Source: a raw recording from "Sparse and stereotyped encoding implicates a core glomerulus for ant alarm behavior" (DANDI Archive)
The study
The authors image odour-evoked calcium responses in the antennal lobe, the brain's first smell centre, of living clonal raider ants (Ooceraea biroi). They ask how alarm pheromones are represented across glomeruli and how alike this is between individuals.

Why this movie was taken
It is one of many recordings, from the unilateral alarm pheromone set, in which ants receive alarm pheromones, general odorants or paraffin oil (negative control). Here a worker aged 92-99 days as an adult gets 48% 4-methyl-3-heptanol, an alarm pheromone, from 2.3 to 7.3 s. GCaMP6s (ObirOrco-QF2, 15xQUAS-GCaMP6s) in olfactory sensory neuron axons brightens as calcium rises. Right antennal lobe; up is lateral, right is anterior, though the picture may be rotated or mirrored. Two-photon, 40 volumes about 1.2 s apart (0-47.18 s); 0.385 µm per pixel. Left: fluorescence, dim planes brightened, fixed contrast. Right: rise (dF/F) over the first two volumes, black 0% or less to white +150%; falls are not shown. Both are maximum projections of 8 of 33 planes, 35-140 µm deep, so depth is lost. Sideways shifts were corrected, but not depth drift or bleaching; movement can cause speckle, patches or bright edges at right.

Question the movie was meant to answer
Does fluorescence in the antennal lobe change around the odour, and if so where, when and for how long?

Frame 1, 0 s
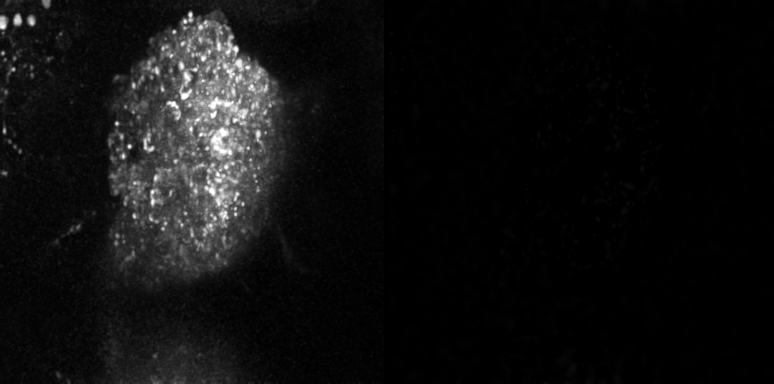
The antennal lobe is at rest here, before the alarm pheromone arrives. It is packed with axon terminals of olfactory sensory neurons whose cell bodies lie in the antenna. In insects generally, neurons that use the same odorant receptor, paired with the co-receptor Orco, send their axons to the same glomerulus. There they drive projection neurons and local interneurons, which are not labelled here. Clonal raider ants have about 500 glomeruli, so an odour can be encoded by which ones respond.

When an odorant opens the receptor channels, spikes travel to the terminals and calcium enters, triggering transmitter release; GCaMP6s reports that calcium. The experiment asks which terminals 4-methyl-3-heptanol recruits, and for how long.

Labelled axons fill the lobe with a dense meshwork of bright puncta, probably varicosities and small axon bundles. Curved and ring-like strands probably mark axons skirting glomerular rims, although overlapping depths blur individual boundaries. These steady differences in brightness mostly reflect axon density, sensor level and resting calcium, so a bright site need not be an active one. The rise map is almost empty, as it must be, because this volume helps define its own baseline.

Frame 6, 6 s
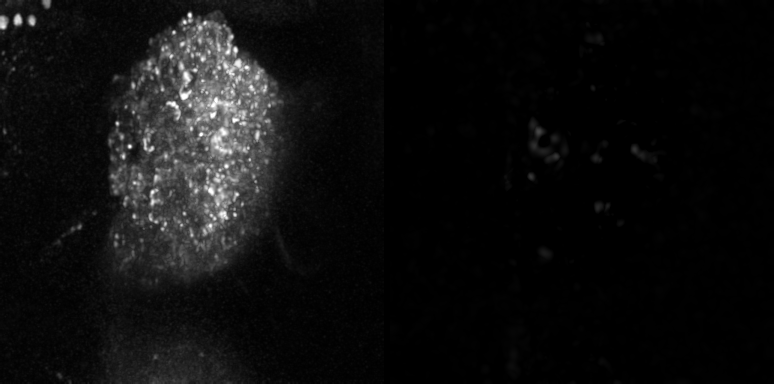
The lobe is about 4 s into the odour, and a small set of axon terminals has probably begun to take up calcium, while most of the roughly 500 glomeruli's worth of labelled axons shows no rise. The clearest candidate is a cluster just posterior of the lobe's centre (if the stated orientation holds). Its rise was absent at 4 s, appeared at 5 s and persists at 6 s as a broken ring, perhaps one glomerulus or neighbouring glomeruli overlapping in depth. Odour travel to the antenna and GCaMP6s kinetics could contribute to the delay after 2.3 s.

The scattered anterior patches are weaker evidence: one site had already risen at 1 s, before the odour, so spontaneous firing or movement could explain it. Meanwhile a bright anterior tuft and fine axons outside the lobe have dimmed. This suggests bleaching or depth drift, and drift could also create apparent rises. Even the central cluster therefore needs to be judged by whether it fades after odour offset.

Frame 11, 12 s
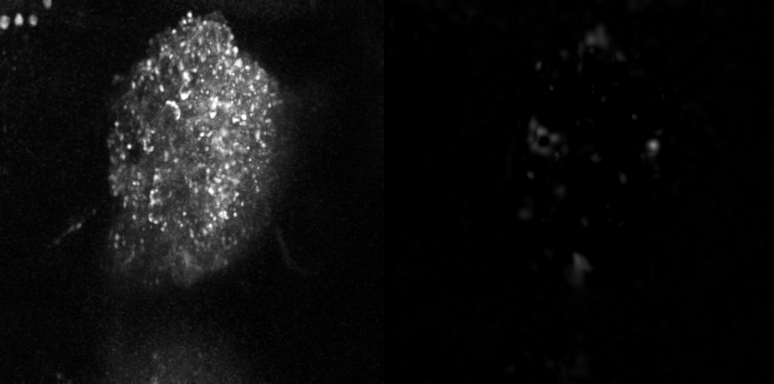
Axon terminals at the medial margin of the lobe have probably begun a calcium response to the odour. A patch there, about 8 by 14 µm, was blank through most of the odour pulse, appeared at 8 s, peaked near 40% above baseline at 10 s and is still raised at 12 s. Its fluorescence itself rose while neighbouring axons dimmed. Onset near odour offset is not too late: in this preparation responses are typically not seen in the first five volumes and are measured in volumes 9 to 14 (PMC11265976). A patch at the matching place rose at about the same time in this ant's repeat with the same odour and in another ant, so a chance depth shift is unlikely, though movement locked to the stimulus is not excluded.

The central ring is still raised almost 5 s after offset, by lingering pheromone, prolonged firing or displaced tissue; the repeat shows no such ring. The lateral-tip rise, faint since 2 s, strengthens at 8 s. It and the ring both weaken at 11 s and recover at 12 s as the bright crescent of axons also changes, so movement contributes there. A new anterior-edge spot starts at 7 s, about 6 µm from the early anterior site, which fades as the spot grows. Most labelled axons still show no rise.

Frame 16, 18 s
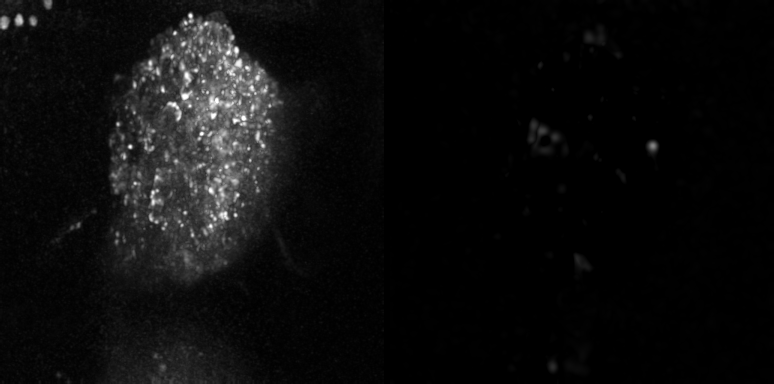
By 18 s, almost 11 s after the odour ended, calcium in the medial terminals probably remains raised. The patch looks weaker on the rise map, from about 35% at 12 s to 22%, but labelled axons throughout the lobe have been dimming too. Compared with its neighbours it stays about 25% brighter than at the start, so bleaching or drift may account for much of the apparent fade. The central ring and the anterior-edge spot hold nearly steady. GCaMP6s decay alone is probably too fast to maintain any of these, leaving sustained receptor-neuron firing, lingering pheromone or, especially for the ring and spot, displaced tissue. The ring form itself does not decide: in honeybees, sensory axons are mainly restricted to the outer region of each glomerulus (PMC4148592), so one active glomerulus could look hollow, but so could a shifted rim.

The lateral-tip rise weakens unevenly, and many small scattered patches from 12 s are gone, as expected if the lobe is settling in depth. Displacement gains support from a small rise that becomes distinct at 13 s and persists in tissue medial to the lobe, where faint puncta are visible. Most labelled terminals remain without a rise, so any real response is sparse.

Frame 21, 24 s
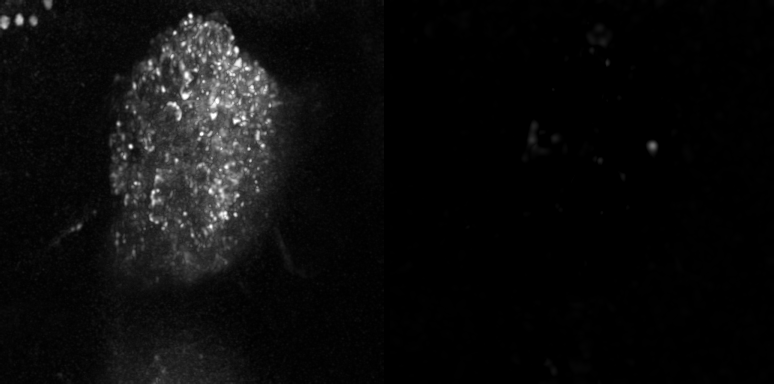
Calcium is probably starting to fall in the medial and central terminals, about 17 s after the odour ended. The central ring is still clear at 19 s, weakens from 21 s, and by 24 s is only a dim, broken remnant. The medial patch has almost disappeared, falling faster than its neighbours, although it is still brighter relative to them than at the start, so the rise map makes its recovery look more complete than it is. Lingering pheromone clearing from the antenna, or receptor neurons slowly ceasing to fire, could produce this late decline.

Movement overlaps with it. At 19 s small rises flicker on medial to the lateral tip and just anterior of centre, and most are gone by 24 s. The rise in tissue medial to the lobe also dims, and a small ring of axons in the medial half of the lobe becomes clearer from 21 s without a matching strong rise, probably another glomerular rim coming into view.

The anterior-edge spot dims only slightly. It does not follow the ring, which suggests a displaced bright axon bundle or long-lasting firing. In this ant's repeat a spot at the same place rose at about the same time, so a link with the odour, through calcium or stimulus-locked movement, is not excluded.

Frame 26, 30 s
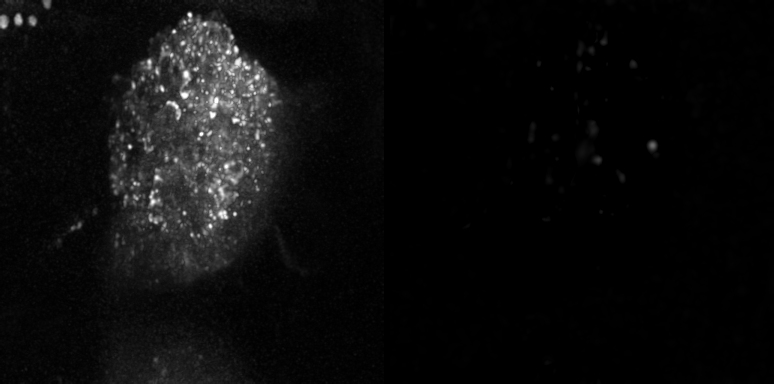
Labelled axon terminals now show a renewed scatter of small rises, but these began about 20 s after the odour ended, so they are unlikely to be a direct response to the pheromone. They appear together at 27 s in the lateral tip and the anterior half of the lobe, including a faint diffuse patch just anterior of centre, and most persist to 30 s. Some of these sites had already flickered at 19 s. A small depth shift that repeatedly brought different axons into the imaged planes would fit best. Spontaneous receptor-neuron firing is possible, but would have to begin at many sites at once. Bleaching alone cannot create rises.

The central ring continues to fade, to a few faint specks. That is what returning calcium would look like, but the same shift could have removed part of it. The medial patch no longer shows on the rise map, consistent with calcium returning towards rest, although general dimming hides any small remaining rise. The lateral-tip rise, briefly clearer at 25 s, breaks into separate spots, and the rise in tissue medial to the lobe is nearly gone by 30 s. The anterior-edge spot dims only a little, so it does not share the ring's recovery.

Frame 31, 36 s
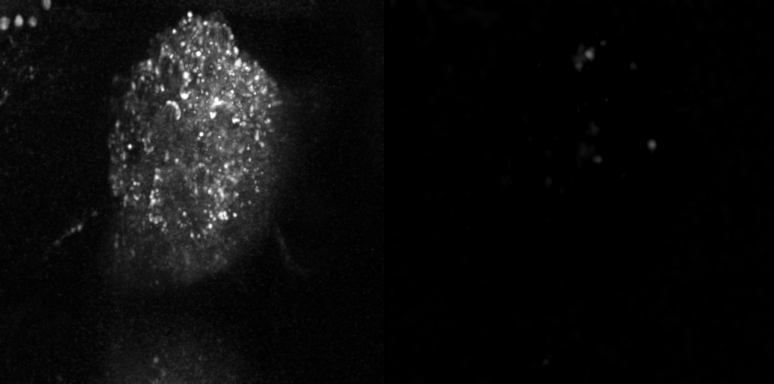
Labelled terminals gain one new rise 27 s after the odour ended, probably because the tissue moved rather than because the pheromone acted so late. It appears at 34 s just medial to the lateral tip and strengthens to 36 s, where a bright punctum stands out among the axons. At the same moment, puncta appear well posterior of the lobe, in tissue that was almost blank, and an axon tuft in the lateral half becomes a longer streak. Such changes inside and outside the lobe fit another small depth shift, although local spontaneous firing could contribute to the new rise.

Most of the small rises that began at 27 s have faded, and the diffuse patch anterior of centre is weaker. The medial ring of axons is also less distinct, as if slipping out of the imaged planes. The central ring shows no renewed rise, so its terminals stay near baseline; the anterior-edge spot persists.

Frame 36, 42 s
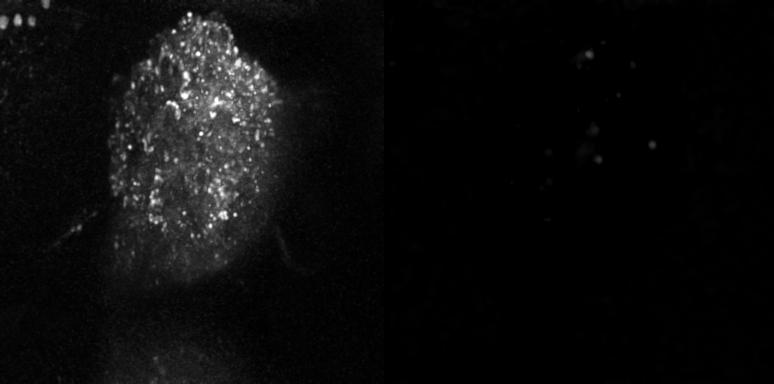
Labelled terminals show no clear new odour response, more than 30 s after the odour ended. The rise medial to the lateral tip holds through 41 s and is weaker at 42 s. A punctum in the anterior-lateral lobe rises briefly, reaching almost 30% at 37 to 38 s and then fading, too late and too brief to link to the pheromone. By 41 s the puncta posterior of the lobe have become fainter, so tissue settling back in depth remains the best guess, though local spontaneous firing could also have started and subsided.

The diffuse patch just anterior of centre strengthens slightly at 40 to 41 s, then weakens again at 42 s. Faint specks near the old central ring vary in much the same way. With no stimulus to pace them, these small shared fluctuations look more like residual tissue movement than a second response, and the ring's terminals show no renewed rise.

The anterior-edge spot is still present but is declining, from almost 50% above baseline at 36 s to about 35% at 42 s, more than the slight general dimming of the lobe over these seconds. Across the rest of the lobe, axons keep their steady pattern without detectable rises.

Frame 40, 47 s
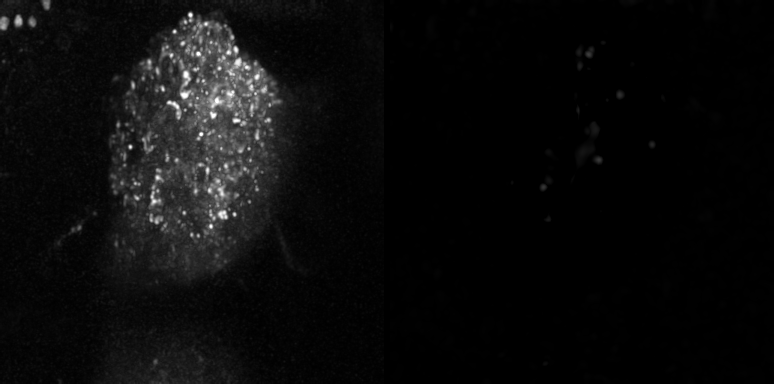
Labelled terminals show another small set of rises about 37 to 40 s after the odour ended, more likely from tissue movement than from a second pheromone response. A compact rise, about 18 µm medial of the old central ring's centre, appears at 44 s and is still present at 47 s, too small and too far off to mark renewed activity in that cluster. At 46 to 47 s, the diffuse patch anterior of centre strengthens, the rise medial to the lateral tip splits into several, and the anterior-lateral punctum last bright at 38 s returns. Over the same seconds the small medial ring of axons becomes clear again, as it did from 21 s, which favours a depth shift, though spontaneous firing remains possible.

The anterior-edge spot dims further, completing a slow decline since 13 s. The medial patch, raised from 8 s and off the rise map by about 24 s, is the best candidate for a sparse odour response, because a matching patch rose at the same time in this ant's repeat. The central ring, raised from about 5 s and fading from 21 s, is weaker: it began earlier, amid scattered movement-like rises, and did not return in the repeat.

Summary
Olfactory sensory neurons carry odour signals from the antenna into glomeruli of the antennal lobe, where calcium entering their terminals triggers transmitter release. In insects generally, neurons sharing a receptor converge on one glomerulus, so the set of active glomeruli can represent an odour. Here the labelled terminals were at rest at 0 s. A central ring-like cluster rose from about 5 s, during the odour (2.3 to 7.3 s), stayed raised to 19 s, weakened from 21 s and was almost gone by 30 s. A patch at the medial margin rose at 8 s, peaked at 10 s and left the rise map by about 24 s. An anterior-edge spot rose from 7 s, peaked at 12 to 13 s and declined slowly to 47 s. The lateral tip was faintly raised from 2 s and stronger from 8 s, but fluctuated with movement. Scattered rises at 19, 27, 34 and 44 to 47 s came largely alongside changes in visible axons that suggest depth shifts. Most terminals never showed a rise. The sensory terminals therefore probably gave a sparse, slow response, mixed with tissue movement.

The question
The movie answers partly. Fluorescence changes around the odour, most convincingly in the medial patch. It starts at 8 s, about 6 s after odour onset, peaks near 40% at 10 s, and lasts roughly 12 to 15 s on the rise map. It probably lasts longer, because the lobe's fluorescence fell by more than a quarter over the movie and weak or late rises are hidden. A matching patch rose at about the same time in this ant's repeat, in its 4-methyl-3-hexanol recording and in another ant given the same odour. The central ring is a weaker candidate: a rise began at its site in the 4-methyl-3-hexanol recording, but not in the repeat. The late scattered rises are unlikely to be odour responses. Movement, a two-volume baseline and the lack of a paraffin-oil trial here prevent firm attribution to the pheromone.

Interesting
1. The medial patch recurs, yet a glomerulus-sized patch in the anterior half, which rose in both other recordings from this ant, stayed silent here. Response failure or a depth shift away from sparsely sampled planes could explain this. Confidence that the medial patch reports calcium is moderate. All 33 planes, repeated trials and an inert red reference label would test both.

2. A bright crescent of axons just anterior of centre dims by about a quarter by 12 s and by more than half by 47 s, faster than its surroundings. It dims similarly in the repeat and less with the other odour, and is bright at the start of all three, so the loss reverses between recordings. Odour-evoked suppression is possible, but depth drift within each recording is more likely, perhaps with bleaching. Confidence in suppression is low. A signed dF/F map from depth-registered volumes, with paraffin-oil trials, would test it.

3. The anterior-edge spot rises to about 80% and outlasts every other early rise. A spot at the same place rose at about the same time in the repeat, but only weakly and later with 4-methyl-3-hexanol. It may be a long-lasting response or an axon bundle displaced in a repeatable way. Confidence in a response is low to moderate. Tracking it in single planes through odour and paraffin-oil trials would help.

